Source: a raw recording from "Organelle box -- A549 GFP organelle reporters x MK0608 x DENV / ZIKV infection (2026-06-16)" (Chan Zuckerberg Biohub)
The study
Live human A549 lung adenocarcinoma cells carrying a GFP organelle marker and an mCherry virus reporter were filmed uninfected or infected with dengue or Zika virus, with MK-0608, an inhibitor of viral genome replication, or its solvent DMSO.

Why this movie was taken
It is one of 16 fields from well D4 (Zika virus plus 30 µM MK-0608), to be compared with infected DMSO wells and uninfected wells with either treatment. Top left: GFP-SEC61B, marking endoplasmic reticulum (ER), as a maximum projection that may not span the whole cell depth. Top right: label-free phase, one plane. Bottom left: mCherry pAL17, a Zika translocation sensor; from general knowledge, such sensors are ER-anchored and enter the nucleus once cut by viral protease. Bottom right: merge, GFP green, mCherry magenta. Four frames at 0, 6, 12 and 18 h after the first; filming began a few hours after virus addition, dose not given. Spinning disk, 0.353 µm per pixel, fixed contrast, gamma 0.7; bright parts can saturate. Bleaching, drift and focus are uncorrected; cells may move, divide or detach between frames. Fields of a well may overlap.

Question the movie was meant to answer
With virus and MK-0608 present, do the sensor's location, the ER marker or the cells change over 18 h, and if so, when and in which cells?

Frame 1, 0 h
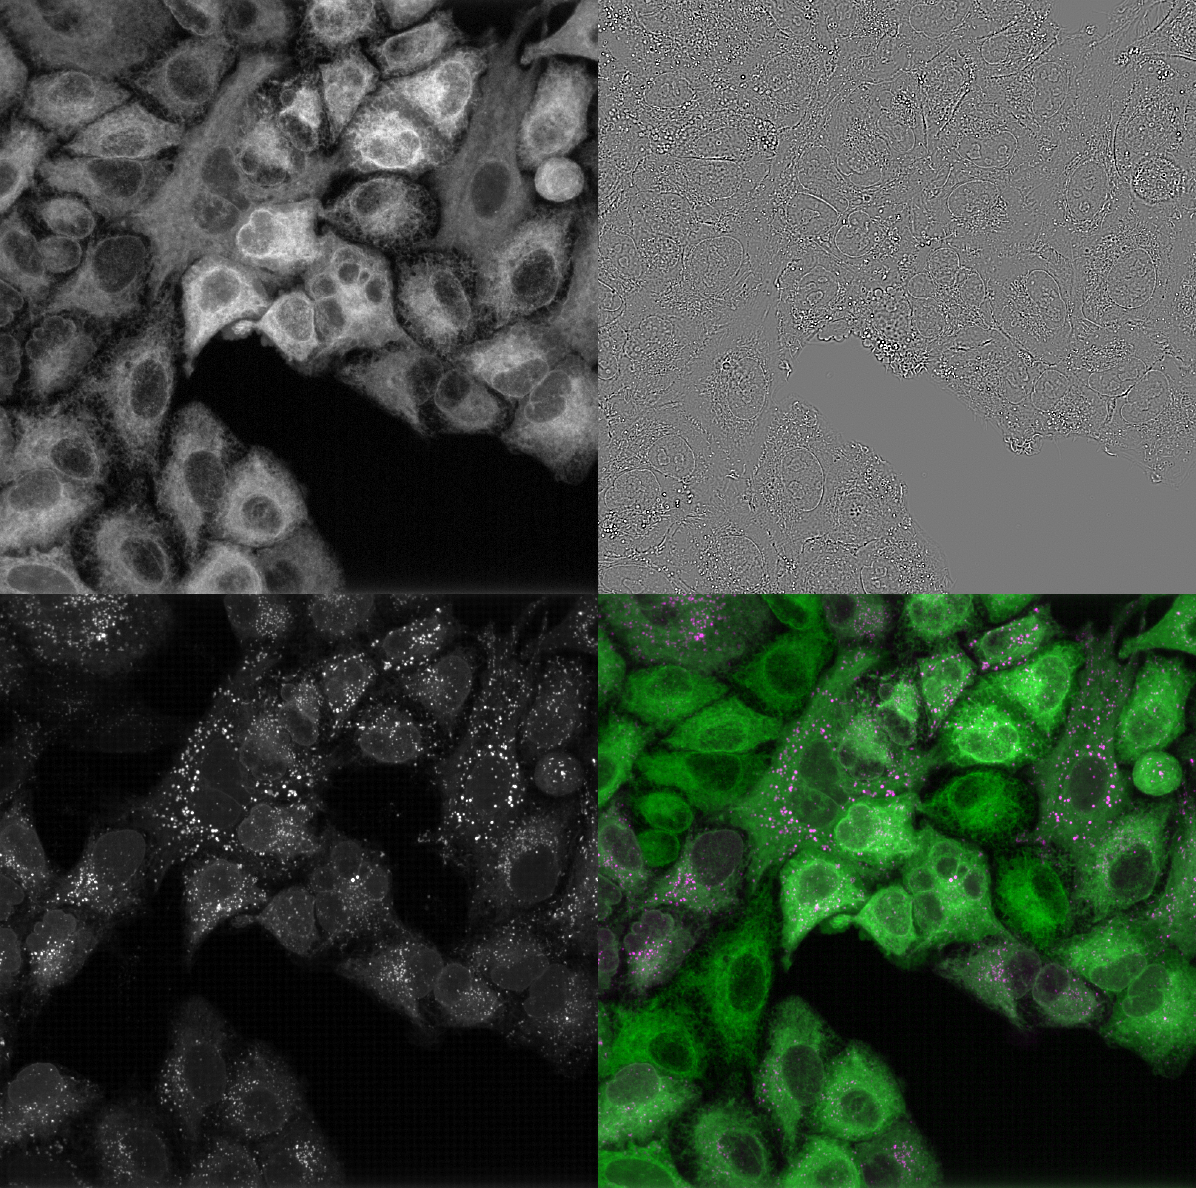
These A549 cells form an epithelial sheet bordering a cell-free gap, and their ER is both the normal site of membrane-protein synthesis and the place where Zika would build its replication machinery. From other work, the incoming RNA is translated at the ER into a polyprotein, which NS2B-NS3 protease helps cut; the polymerase NS5 then copies the genome. MK-0608, a nucleoside analogue, should block that copying (PMC4862633), leaving little protease to release the sensor into nuclei. The movie tests whether that holds.

A few hours after virus addition, the ER looks intact: SEC61B outlines the nuclear envelopes and fills the cytoplasm with a fine network thinning toward cell edges, without the dense perinuclear mass expected of advanced flavivirus infection. Expression varies between cells, and several SEC61B-positive cells carry almost no sensor, so they cannot report protease activity. Sensor-positive cells hold bright cytoplasmic puncta, probably lysosomes or aggregates retaining mCherry, plus a faint haze and nuclear rim. Nuclear haze is mostly at or below that of the cytoplasm. Uninfected cells, with or without drug, show the same puncta and haze, so this is the sensor's baseline, not evidence of early cleavage. Most cells are spread; one is rounded, and one beside the gap contains several round SEC61B-poor compartments. Each has an ER rim and nucleus-like mCherry haze, so it is probably multinucleate or has a deeply lobed nucleus.

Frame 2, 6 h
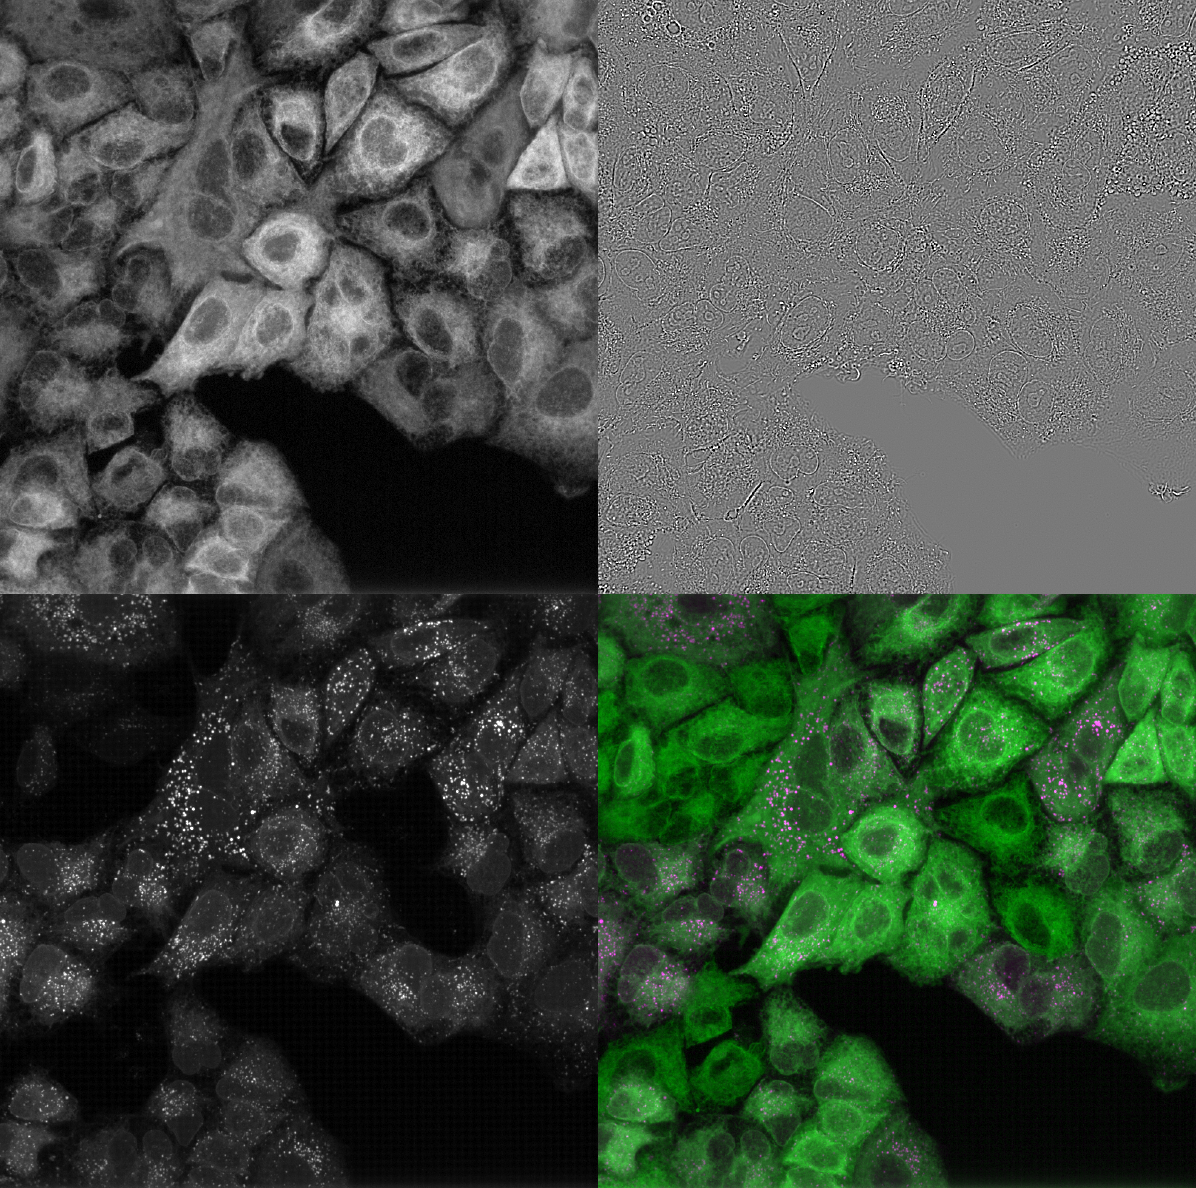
The culture keeps growing and moving, with no sign that viral protease has begun releasing the sensor. Toward the lower-left border, broad cells have given way to more, smaller ones. The rounded SEC61B-bright cell is gone, and small, similarly bright cells now lie near its position, probably mitotic daughters. The neighbouring spread, puncta-rich cell has shortened, and two nuclei and two puncta clusters now occupy its place, as if it had divided or become binucleate. Division was not caught at this interval, so migration could contribute.

mCherry remains mainly in puncta, and nuclear haze stays near its starting level. Time alone could explain that, since few nuclei are clearly filled at 6 h in an infected field without the drug either. The ER is more telling: that untreated field already has many cells with dense ER knots beside the nucleus, whereas here SEC61B still shows nuclear rims and a peripheral network. Blocked genome copying would explain the difference, though fewer infected cells could too. A few cells have mildly compact ER beside an off-centre or lobed nucleus, but uninfected cells look like this as well, so it need not be viral. Cells along the upper border have edged into the gap, and the multi-compartment cell survives; phase shows a nucleolus-like body in one compartment, supporting multiple nuclei.

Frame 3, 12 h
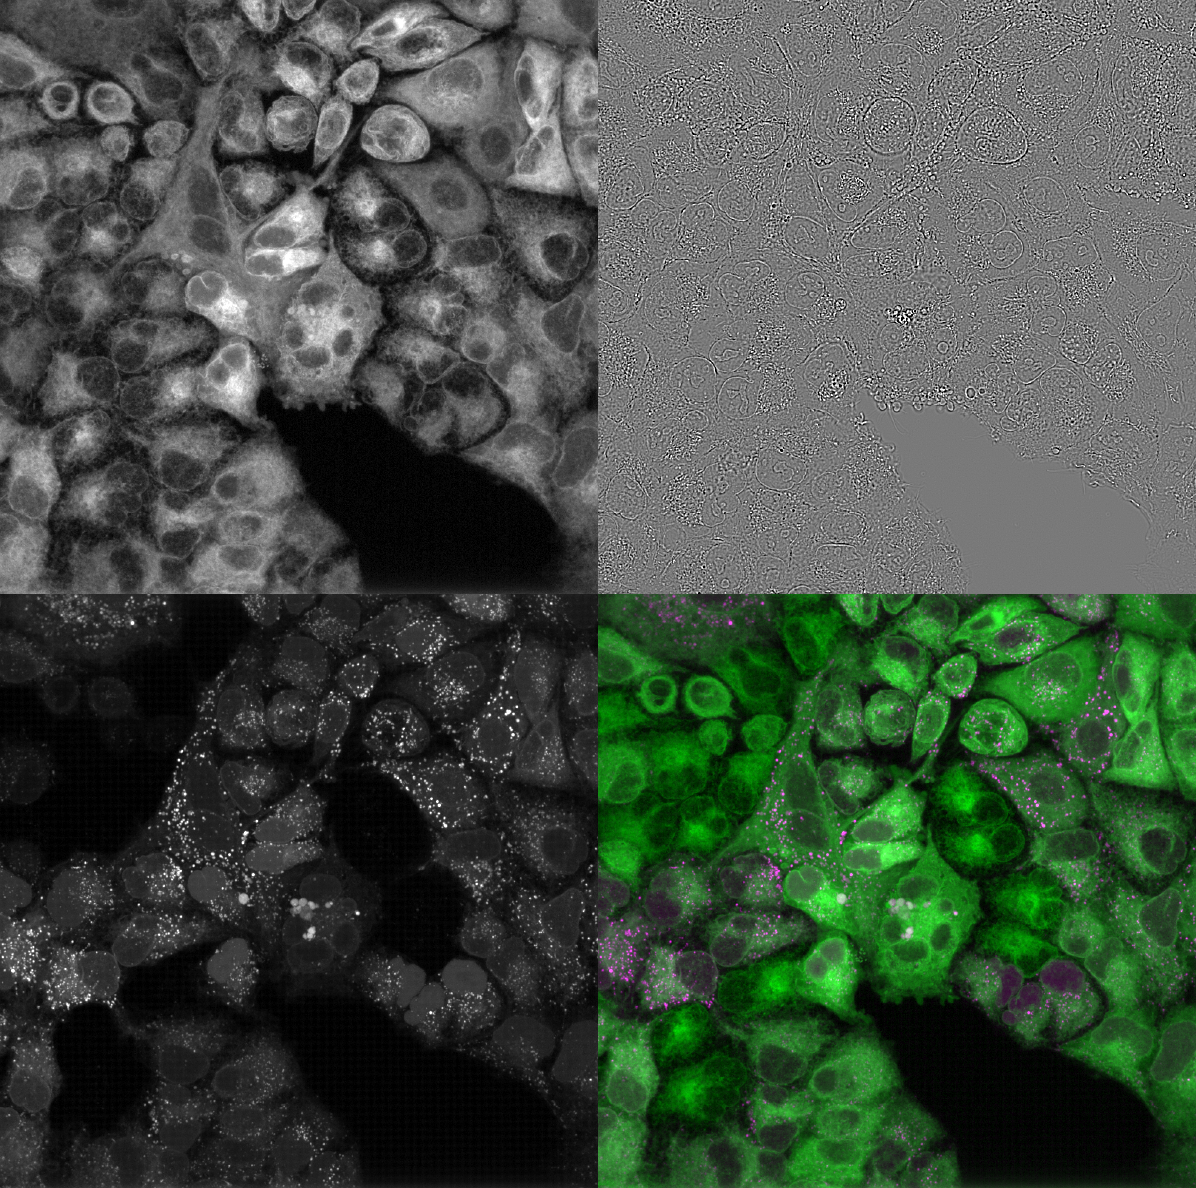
Viral protease has probably begun to act in some cells despite MK-0608, but much later than without it. Sensor now fills nuclei in a cell or pair with several nuclear lobes along the gap, and in cells at the gap's left end and just above it: nuclear mCherry is about 1.1 to 1.25 times the cytoplasmic level, where the lobed group's nuclei were about 0.7 to 0.8 at 6 h. Bleaching could not cause this rise, and uninfected cells, with or without drug, show no such filling. Many sensor-positive cells still have dim nuclei, whereas in an infected field without the drug most nuclei are already bright. Incomplete inhibition fits.

The ER has begun to change too: SEC61B is gathered into compact masses beside indented nuclei in a minority of cells, including cells lacking sensor. From other work, Zika concentrates ER in perinuclear replication compartments (PMC10754076); uninfected sheets, though just as crowded, hardly show such masses.

The sheet still grows. Two SEC61B-bright or sensor-poor cells above the gap each appear to have become two-nucleus pairs. Among several rounded cells, the largest lacks an outlined nucleus and has ER pushed aside, as in mitosis. The multi-compartment cell now holds large bodies bright in both channels, possibly lysosomal or engulfed material, and the cell at the gap's left end has a cluster of phase-visible vesicles beside its nucleus. Cells have closed the gap's left end.

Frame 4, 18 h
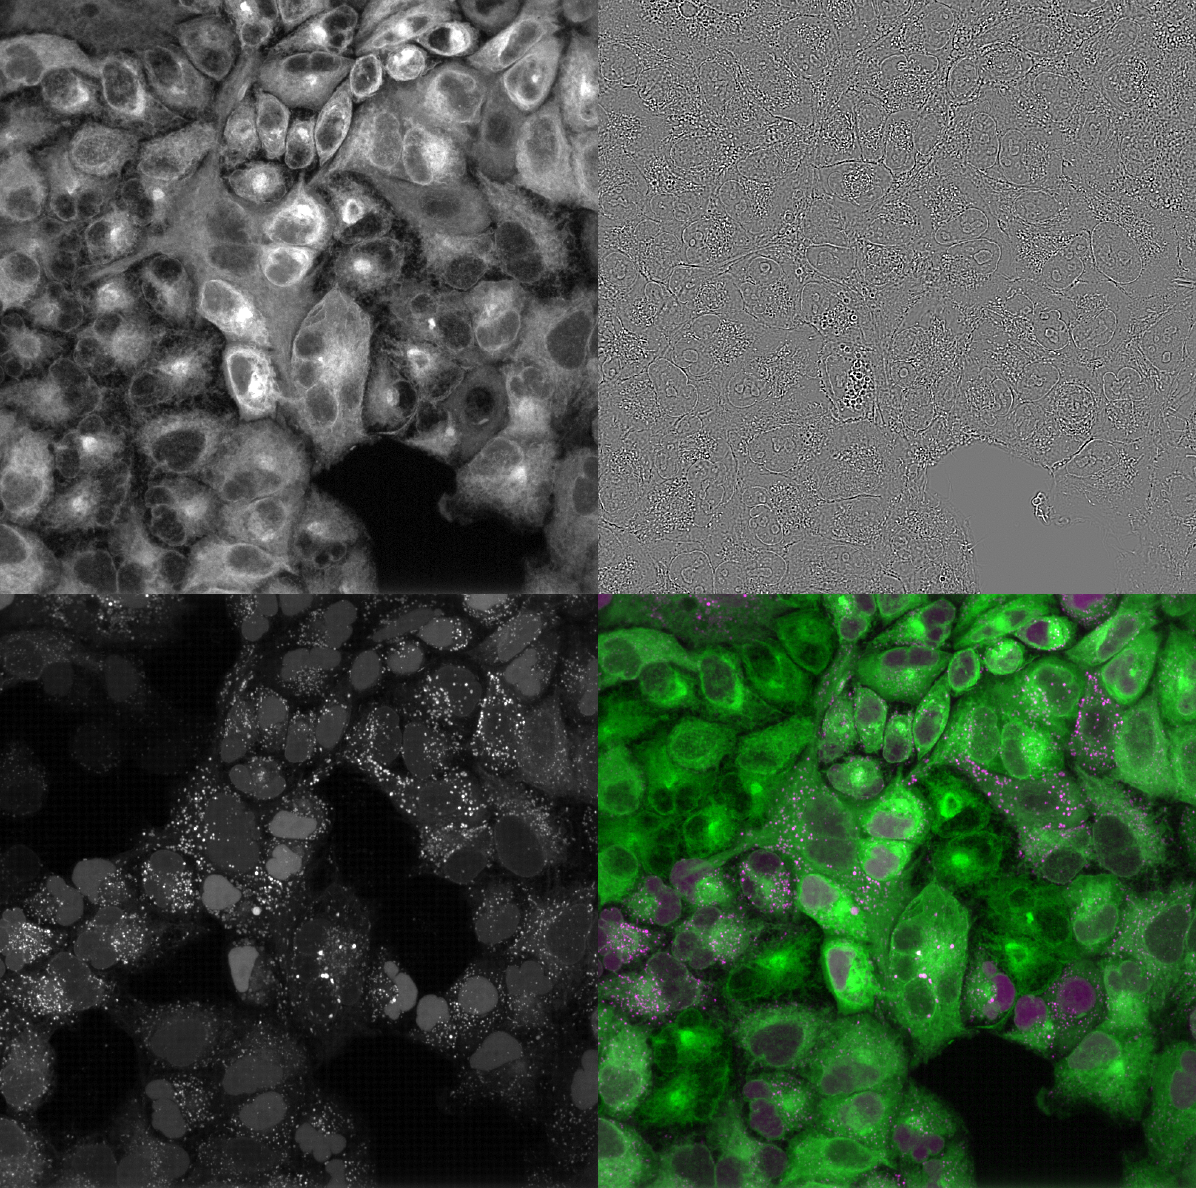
Protease release of the sensor has spread to many more cells, so MK-0608 is delaying infection here without stopping it. The SEC61B-bright pair and the two cells below it now have nuclei more than twice as bright in mCherry as their cytoplasm, their nuclear level having about doubled since 12 h. Weaker nuclear filling appears across the left, upper and lower sheet, while the gap-edge nuclei have brightened further. Uninfected cells, with or without drug, still show no such filling, which argues against leakage, crowding or drug effects. Without drug, infected cells had gone further by 12 h, so the treated sheet lags by more than six hours. From other work in Vero cells, this compound cut Zika RNA only partly at 22 µM and much more at 45 µM or above (PMC4862633), so escape at 30 µM is plausible.

SEC61B has condensed further into juxtanuclear knots in many cells, some ring-like, even in sensor-poor cells, as expected if replication compartments are gathering ER. In the cell at the gap's former left end, which has a bright, indented nucleus, the vesicles have become a large cluster of vacuoles, possibly swollen ER or endolysosomes.

Most cells survive: several rounded at 12 h have respread or apparently divided, favouring mitosis over early death. The multi-compartment cell has elongated, its large bodies reduced to smaller puncta. Its nuclei, and those of the large puncta-rich binucleate cell, stay far dimmer than the brightest, though no longer below their own cytoplasm. The sheet keeps closing the gap.

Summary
Zika builds its replication machinery on the ER. Its protease cuts the ER-anchored sensor, freeing mCherry to enter nuclei. MK-0608 should stop genome copying, so little protease should accumulate. At 0 and 6 h the A549 sheet looked like uninfected cells: SEC61B formed nuclear rims and a peripheral network, sensor sat mainly in puncta, probably lysosomes or aggregates, and nuclei held only weak haze. By 12 h, ER had gathered beside indented nuclei in a minority of cells, and sensor filled nuclei in a few near the gap. By 18 h nuclear sensor was brighter and in many more cells (about 5 clearly filled nuclei at 12 h, about 30 at 18 h), and ER had tightened into juxtanuclear knots (about 10, then 35). An infected field without drug had similar knots by 6 h and filled most nuclei by 12 h. This sequence is best explained by infection delayed but not stopped by the inhibitor, although protease made from incoming genomes could contribute. Meanwhile the cells apparently kept dividing, crowded the sheet and narrowed the gap from about 16% to 5% of the field, with no widespread death visible.

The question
Yes: sensor location and ER both change. Nuclear sensor rises between 6 and 12 h, first in the multi-lobed cell or pair on the gap edge and cells at and above the gap's left end. By 18 h it includes the SEC61B-bright group above the gap and, more weakly, much of the sheet; some cells stay dim. ER compaction begins by 12 h and is widespread at 18 h, including in sensor-poor cells. Cell number appears to increase. The 6, 12 and 18 h frames show this best. Uninfected fields with DMSO or MK-0608 show neither nuclear filling nor ER knots over 18 h, so crowding, drug alone and leakage are unlikely causes. Two other treated fields follow the same timing, while the untreated infected field runs roughly 6 to 12 h ahead. These are single wells, with one untreated infected field compared, so the size of the delay is approximate, and virus dose per cell is unknown.

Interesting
First, ER knots appear before or in more cells than bright nuclear sensor: at 12 h here, and at 6 h in the untreated infected field, where about 25 dense ER masses accompany about 4 clearly filled nuclei. They are nearly absent from uninfected fields and also report in sensor-poor cells. ER remodelling may be an earlier or more sensitive infection readout, although the counts depend on how a bright nucleus is defined. Moderate confidence; test by double-stranded RNA and NS3 staining with electron microscopy.

Second, one cell at the gap's former left end, with nuclear sensor and an indented nucleus, has a vesicle cluster in phase at 12 h that becomes large vacuoles at 18 h. These could be ER-derived, paraptosis-like swelling, or swollen endolysosomes. SEC61B does not clearly outline them and faint round mCherry bodies lie among them, which slightly favours endolysosomes. Some cells in uninfected fields also have clusters of phase-visible globules, so a viral cause is unproven; test with lumenal ER and LAMP1 markers and longer, faster imaging.

Third, the large binucleate cell and the multi-compartment cell keep diffuse ER and comparatively dim nuclei while neighbours change. They may be uninfected, late, or diluting the signal. Large size or many nuclei is not itself protective: in another field of this well, a giant multinucleate cell gathers its ER centrally by 12 h and fills all its nuclei by 18 h. Low confidence; test by relating cell size and sensor level to viral RNA in single cells.

